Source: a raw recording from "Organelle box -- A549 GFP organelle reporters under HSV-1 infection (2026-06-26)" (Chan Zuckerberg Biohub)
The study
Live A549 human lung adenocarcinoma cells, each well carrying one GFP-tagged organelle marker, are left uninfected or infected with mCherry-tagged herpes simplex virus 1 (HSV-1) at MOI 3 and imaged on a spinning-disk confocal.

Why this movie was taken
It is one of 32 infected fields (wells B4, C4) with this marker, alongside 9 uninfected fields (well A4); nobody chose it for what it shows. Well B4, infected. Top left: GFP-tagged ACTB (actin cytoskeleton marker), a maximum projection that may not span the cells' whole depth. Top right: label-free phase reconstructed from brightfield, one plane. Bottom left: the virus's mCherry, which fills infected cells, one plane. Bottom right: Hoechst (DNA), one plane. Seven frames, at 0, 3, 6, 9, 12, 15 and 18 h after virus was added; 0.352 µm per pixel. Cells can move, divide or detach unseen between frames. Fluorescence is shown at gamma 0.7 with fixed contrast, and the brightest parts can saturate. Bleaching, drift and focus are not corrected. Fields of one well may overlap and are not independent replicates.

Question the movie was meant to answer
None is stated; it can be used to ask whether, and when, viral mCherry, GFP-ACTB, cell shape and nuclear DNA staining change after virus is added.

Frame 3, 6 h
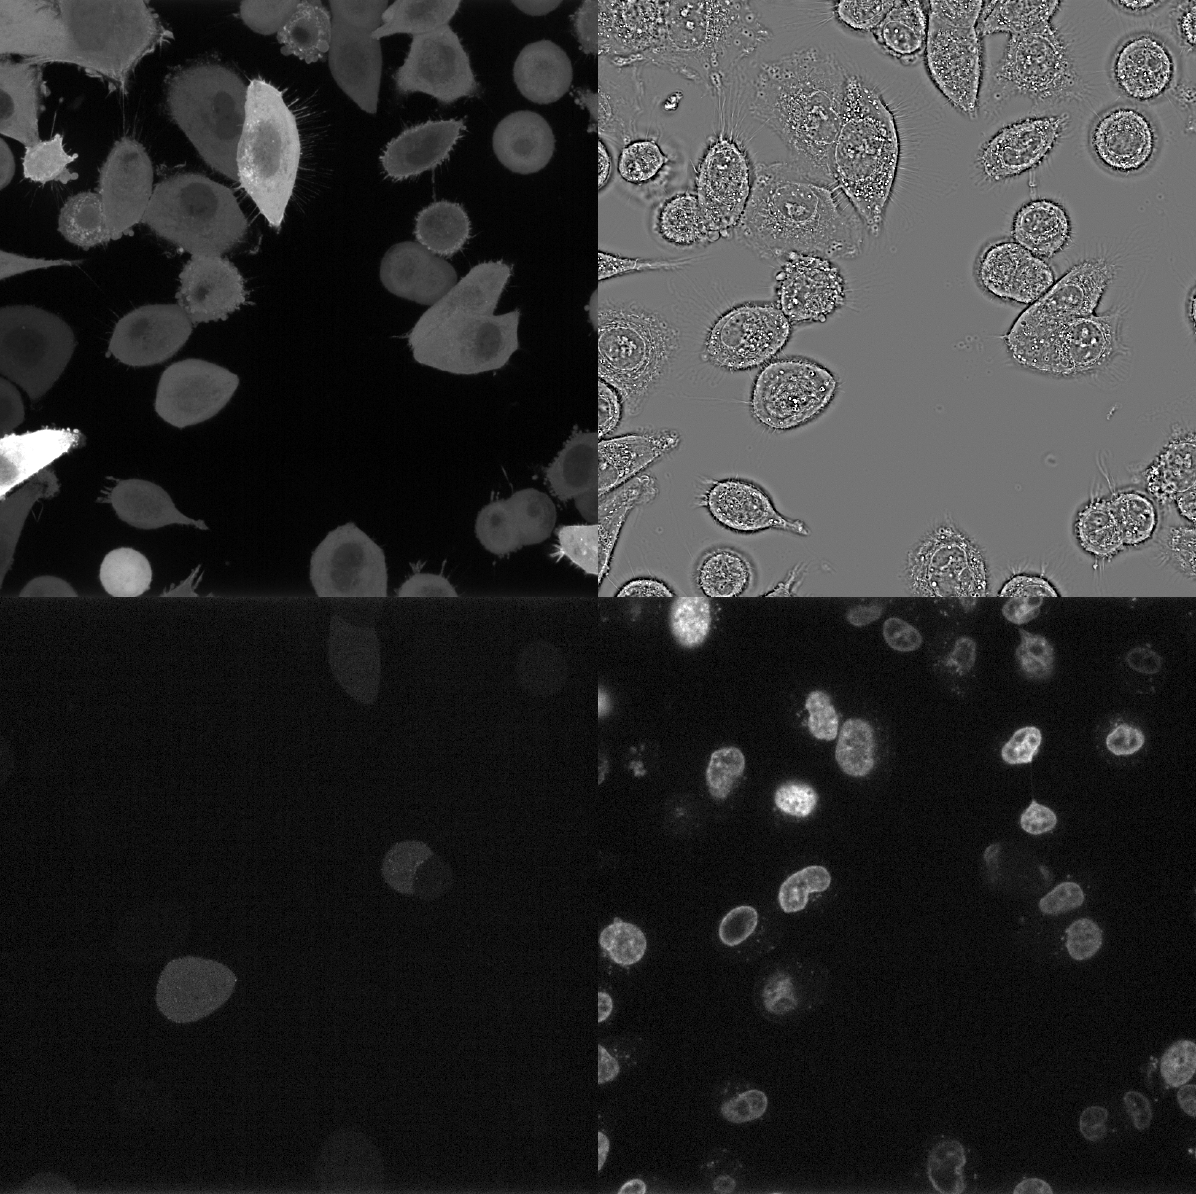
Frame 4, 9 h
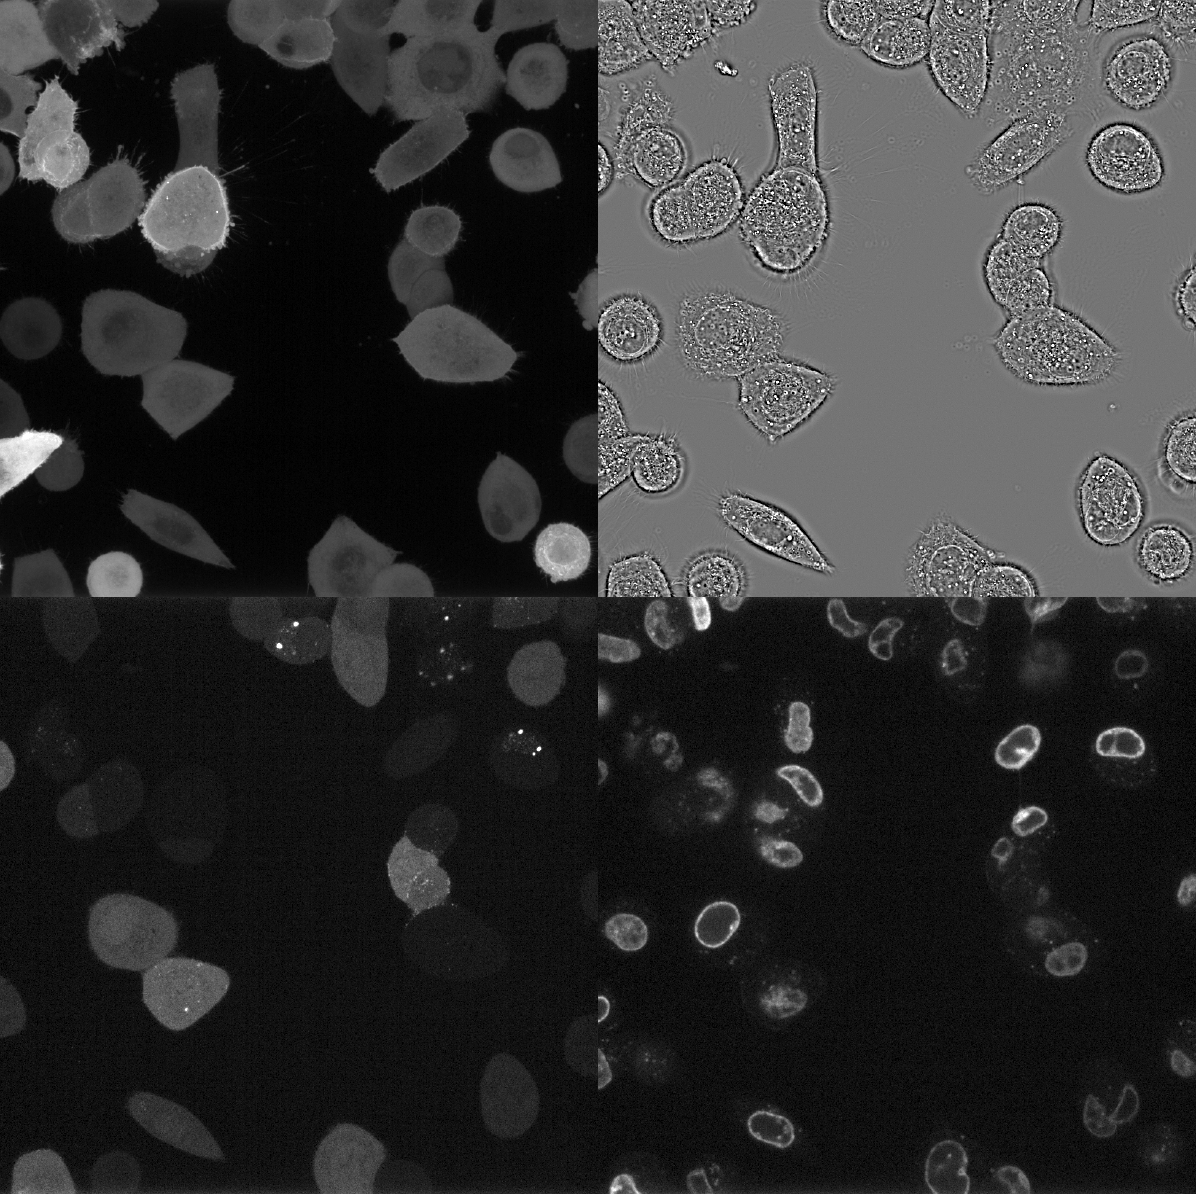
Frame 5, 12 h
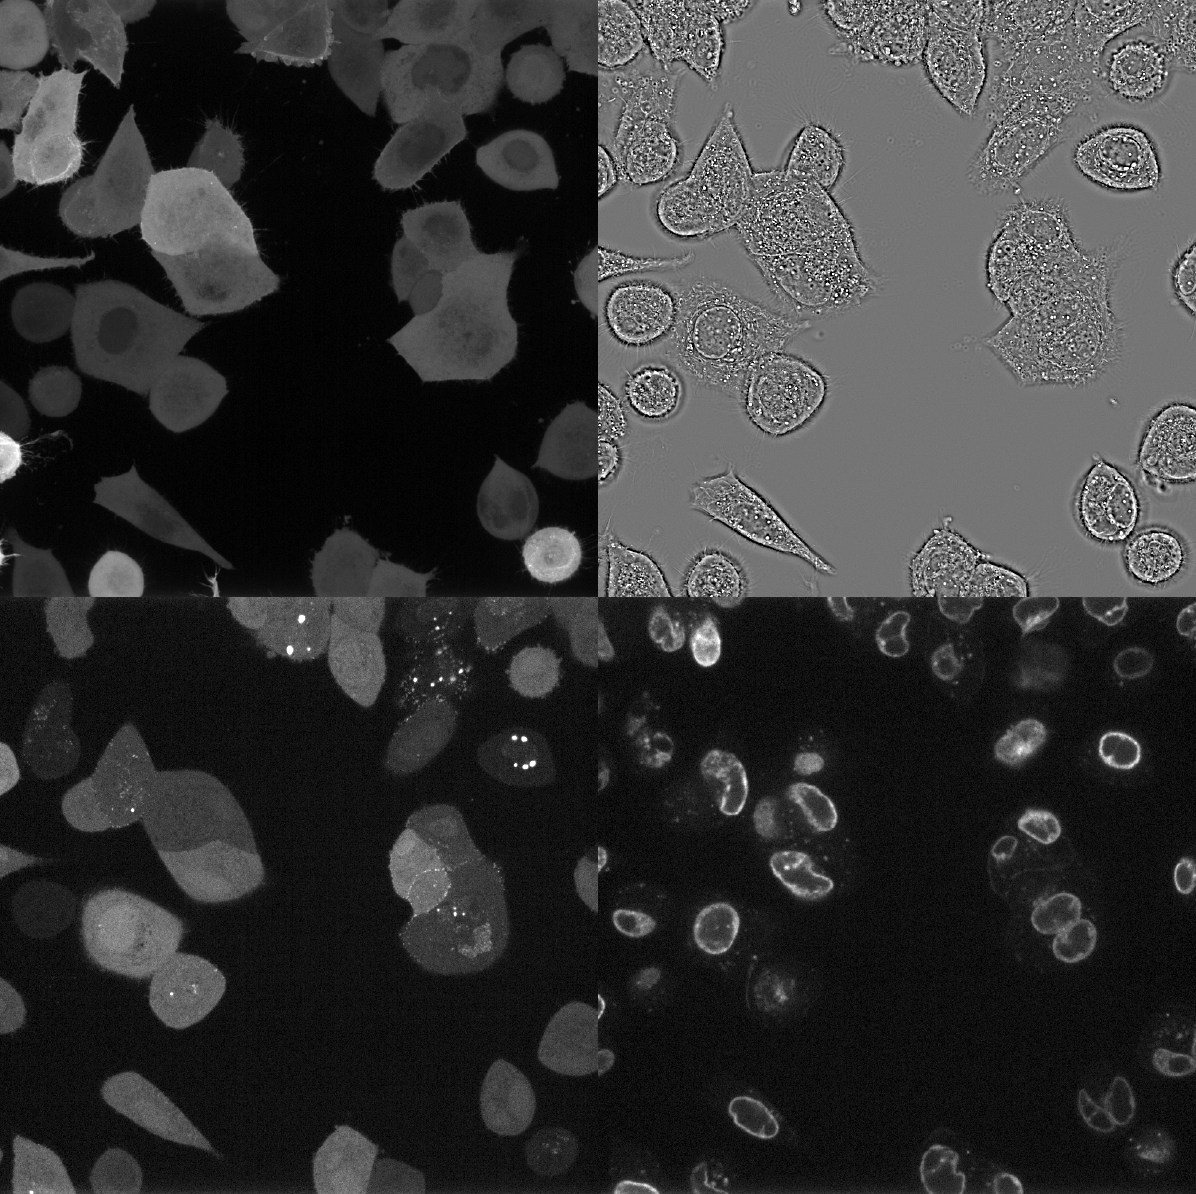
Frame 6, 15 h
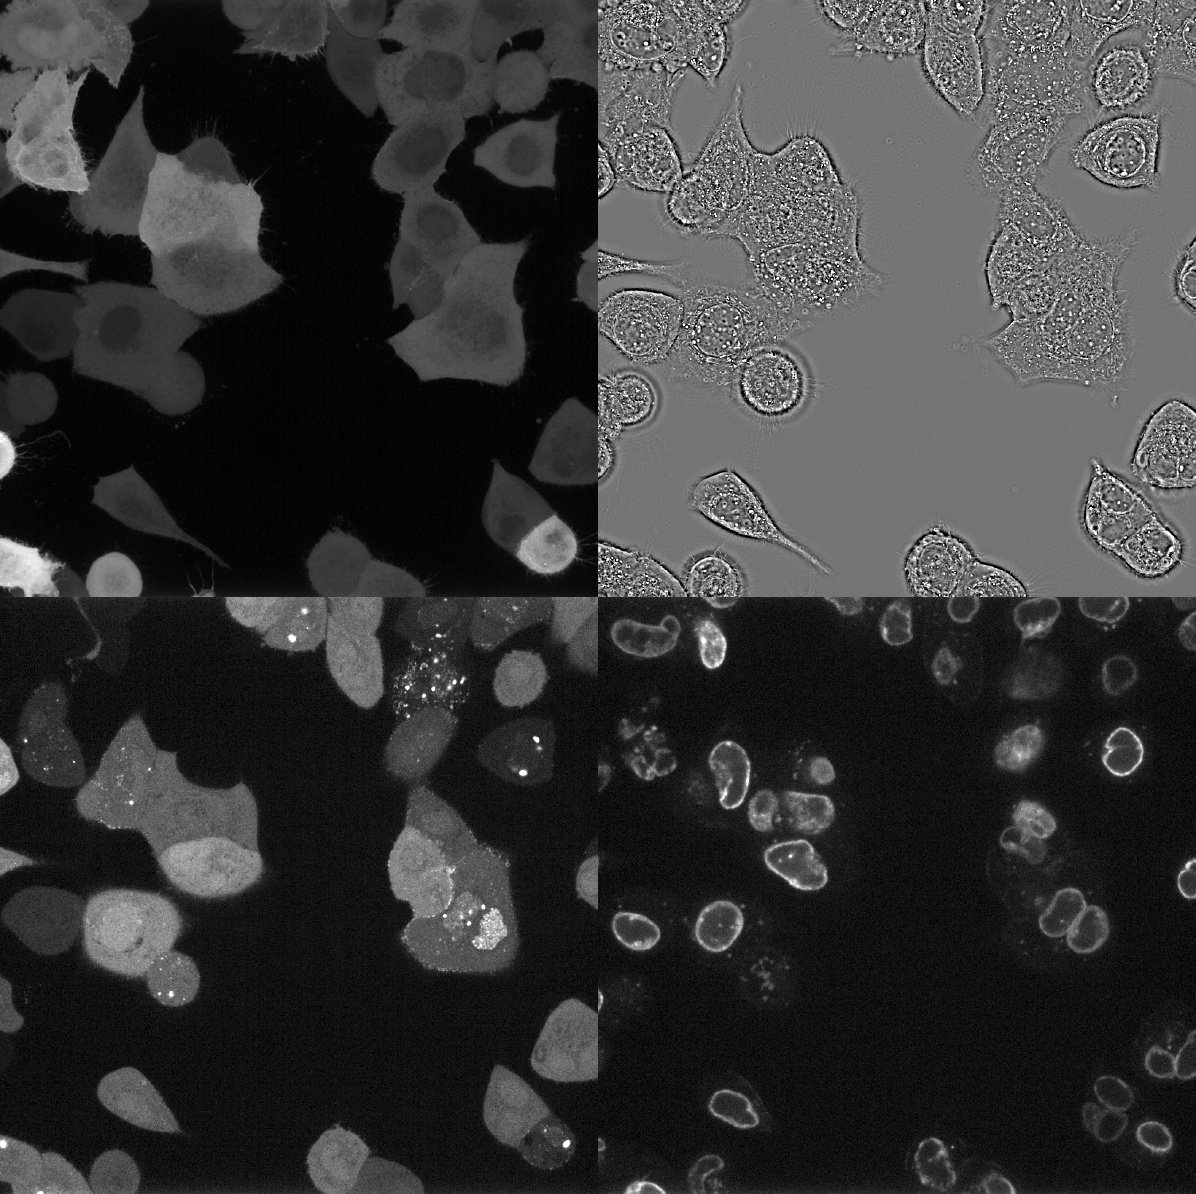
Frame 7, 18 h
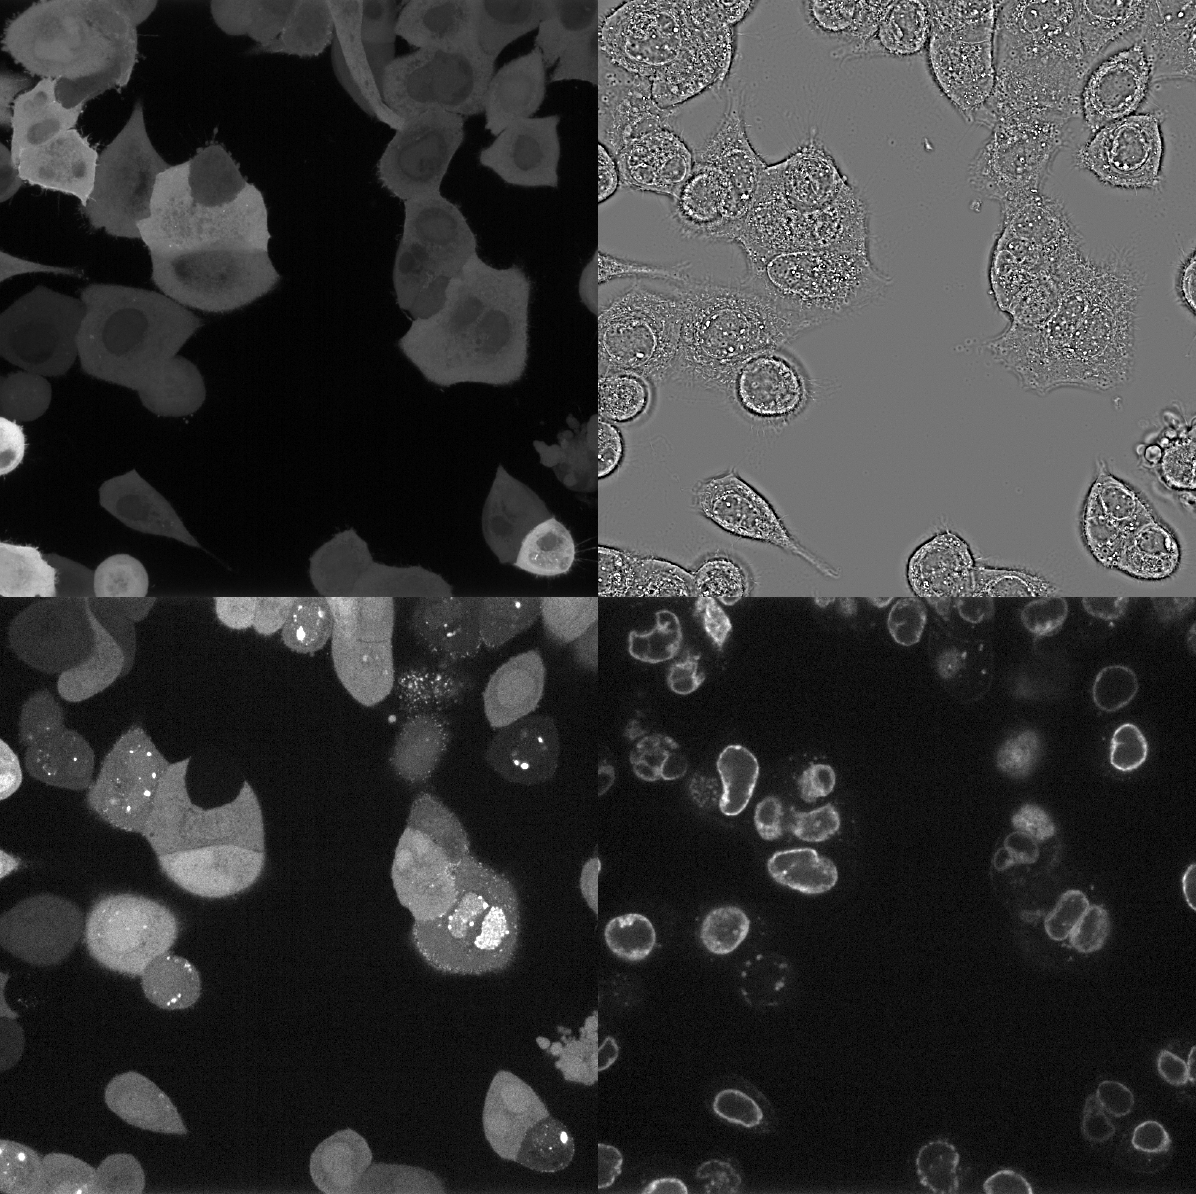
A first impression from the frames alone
A class of infected cells keeps a few large mCherry foci with weak diffuse reporter. Frames: the rounded right-hand cell has a remodelled Hoechst-ring nucleus and a few very bright foci along its rim from 9 to 18 h, yet its diffuse mCherry stays well below that of neighbours that fill evenly. The foci stay few and large and do not turn into the granular patch seen in the large right-hand cell. Inference: this may be a distinct or stalled infection state, a nuclear assembly focus, or aggregated reporter. Strong chromatin displacement with little diffuse reporter makes a simply later start less likely, but does not exclude it.

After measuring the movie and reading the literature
Bright viral clumps in nuclei, not a class
In the four infected fields examined, 32 of 92 herpes-infected cell nuclei held bright clumps of the virus's red label at 18 hours, but only 2 of those 32 were otherwise dim, so the dim cell with clumps that was flagged looks like one extreme of a range and not a separate kind of infection.

Herpes simplex virus pushes host chromatin into a shell and assembles capsids in the space inside. The reader noticed a cell with such a shell, a few brilliant mCherry foci and little diffuse mCherry, and proposed a distinct or stalled infection.

What would settle the cause cannot be run here: the tag's identity, capsid staining, electron microscopy and full stacks. The mechanism below is therefore inference.

The cell is as described, except that its foci are inside the nucleus, not at the cell's rim. Its diffuse signal stops at 5 units while the infected median reaches 24, and foci carry 37-52% of its nuclear signal.

The class is not supported. At 18 h, 32 of 92 infected nuclei in four fields have large foci, and 2 of those 32 are dim, against 9 of 60 without foci. At 9 h the association runs the other way: nuclei with foci are brighter (17.5 against 6.3, p = 0.0001); at 12, 15 and 18 h no difference is shown. Of 50 cells tracked from 9 to 18 h, only the flagged one keeps large foci while dim for two or more frames. In the reader's favour, nuclei with foci in the main field at 15 h tend to be dimmer (10.6 against 22.9, p = 0.064), and the focus share falls as diffuse signal rises, partly by arithmetic. The first is gone by 18 h and absent from the other fields at 15 h. One other nucleus passes from fine granules to large foci, so in that case at least the two patterns are stages.

The best explanation is nuclear accumulation of a labelled viral product on top of wide variation in viral expression. Nuclei with foci have extranuclear puncta more often (16 of 32 against 14 of 60 at 18 h), which fits label on particles, though not at every cut-off. A mixed stock or simple reporter aggregation remains possible, as the record does not name the tag.

The nearest opened paper, PMC3432071, reports large nuclear aggregates of fluorescent VP26 in a growing fraction of HSV-1-infected cells; PMC6570482 reports extreme expression differences. What is left is one live, per-cell comparison.

Could the data's form produce it? mCherry is one plane, not a projection or average, so projection cannot create foci, but off-plane foci are missed and focus-free counts are upper bounds. Clipping makes focus share a lower bound. Size reduction blurs small granules, and three-hour sampling hides brief stages. Two uninfected fields show no foci at any time. Only two infected wells were seen, fields may overlap, nuclei are not independent, and tracking favours cells that move little.

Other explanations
1. Distinct or stalled infection state (10% for the flagged cell, about 3% as a class). For: diffuse flat from 12 to 18 h, highest focus share, and dimmer cells with foci in the main field at 15 h. Against: counts in the other three fields; a flat 12-18 h course (ratio 0.85-1.15) is seen in 7 of 25 tracked cells never showing large foci and 9 of 25 showing them; of 8 cells with foci at some time and diffuse <8 at 12 h, 6 rose at least 1.5-fold by 18 h.
2. Mixed virus stock, some genomes making fused and some free mCherry (about 15%, compatible with the best explanation). For: nuclear and extranuclear puncta co-occur; half of tracked cells never show large foci. Against: 9 cells were mCherry-positive without large foci at 9 h and gained them later; single plane. Untested.
3. Aggregated reporter without viral structure (about 20%, overlaps with the best explanation). Not separable here.
4. Later start. Unlikely for the flagged cell, with foci and a ring nucleus at 9 h; plausible for other dim cells that later filled.
5. Optical or display artefact. Rejected for the foci: they recur in the same nucleus over frames and controls are clean. Clipping limits intensities only.

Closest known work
Nearest: PMC3432071 (passages opened). HSV-1 with fluorescent VP26 forms large nuclear aggregates in part of the cells (25% of nuclei at 6 h, 70% by 10 h for one strain; few and late, by 12 h, in wild type); they hold most capsid proteins, often without capsids, and resemble assemblons. Same: large intranuclear foci in a growing fraction of infected cells with marginalised chromatin. Differs: known tag, fixed or correlative Vero and RPE cells. Left as new: only the live per-cell comparison of foci with diffuse reporter in A549 cells, not seen in the passages read.
PMC12716837 (passages opened): eYFP-VP26 nuclear puncta and clusters, assemblons in some mutants, cells progressing at different rates.
PMC6570482 (passages opened): extreme cell-to-cell variation in HSV-1 expression, including abortive infection; covers the dim tail, not foci.
PMC10374626 (passages opened): general heterogeneity only.
PMC2913958 and PMC6832731 (not opened; search abstracts): nuclear capsid aggregation with mutated VP26; chromatin marginalisation.

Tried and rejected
A fixed focus threshold made cells with foci look brighter at 18 h too; shot noise in bright nuclei can cause this, so a noise-scaled detector was used. That detector is less sensitive in bright nuclei, so it may favour finding foci in dim ones, a bias towards the reader's claim. The rim/centre Hoechst ratio did not separate visible rings and was not used, so chromatin displacement was judged by eye. Rim enrichment was not found: 333 focus-time points, median 0.46 of nuclear area from the edge. Phase is higher at foci than at equal depth (77% of 310), but focus-free infected nuclei show beads too. Falling focus number with coarsening was not shown (16 to 18). In my first draft I called foci unrelated to diffuse level; the 9 h result does not allow that, and it is withdrawn. Counts of extranuclear puncta changed slightly between runs (17 or 16 of 32); the later run is used.

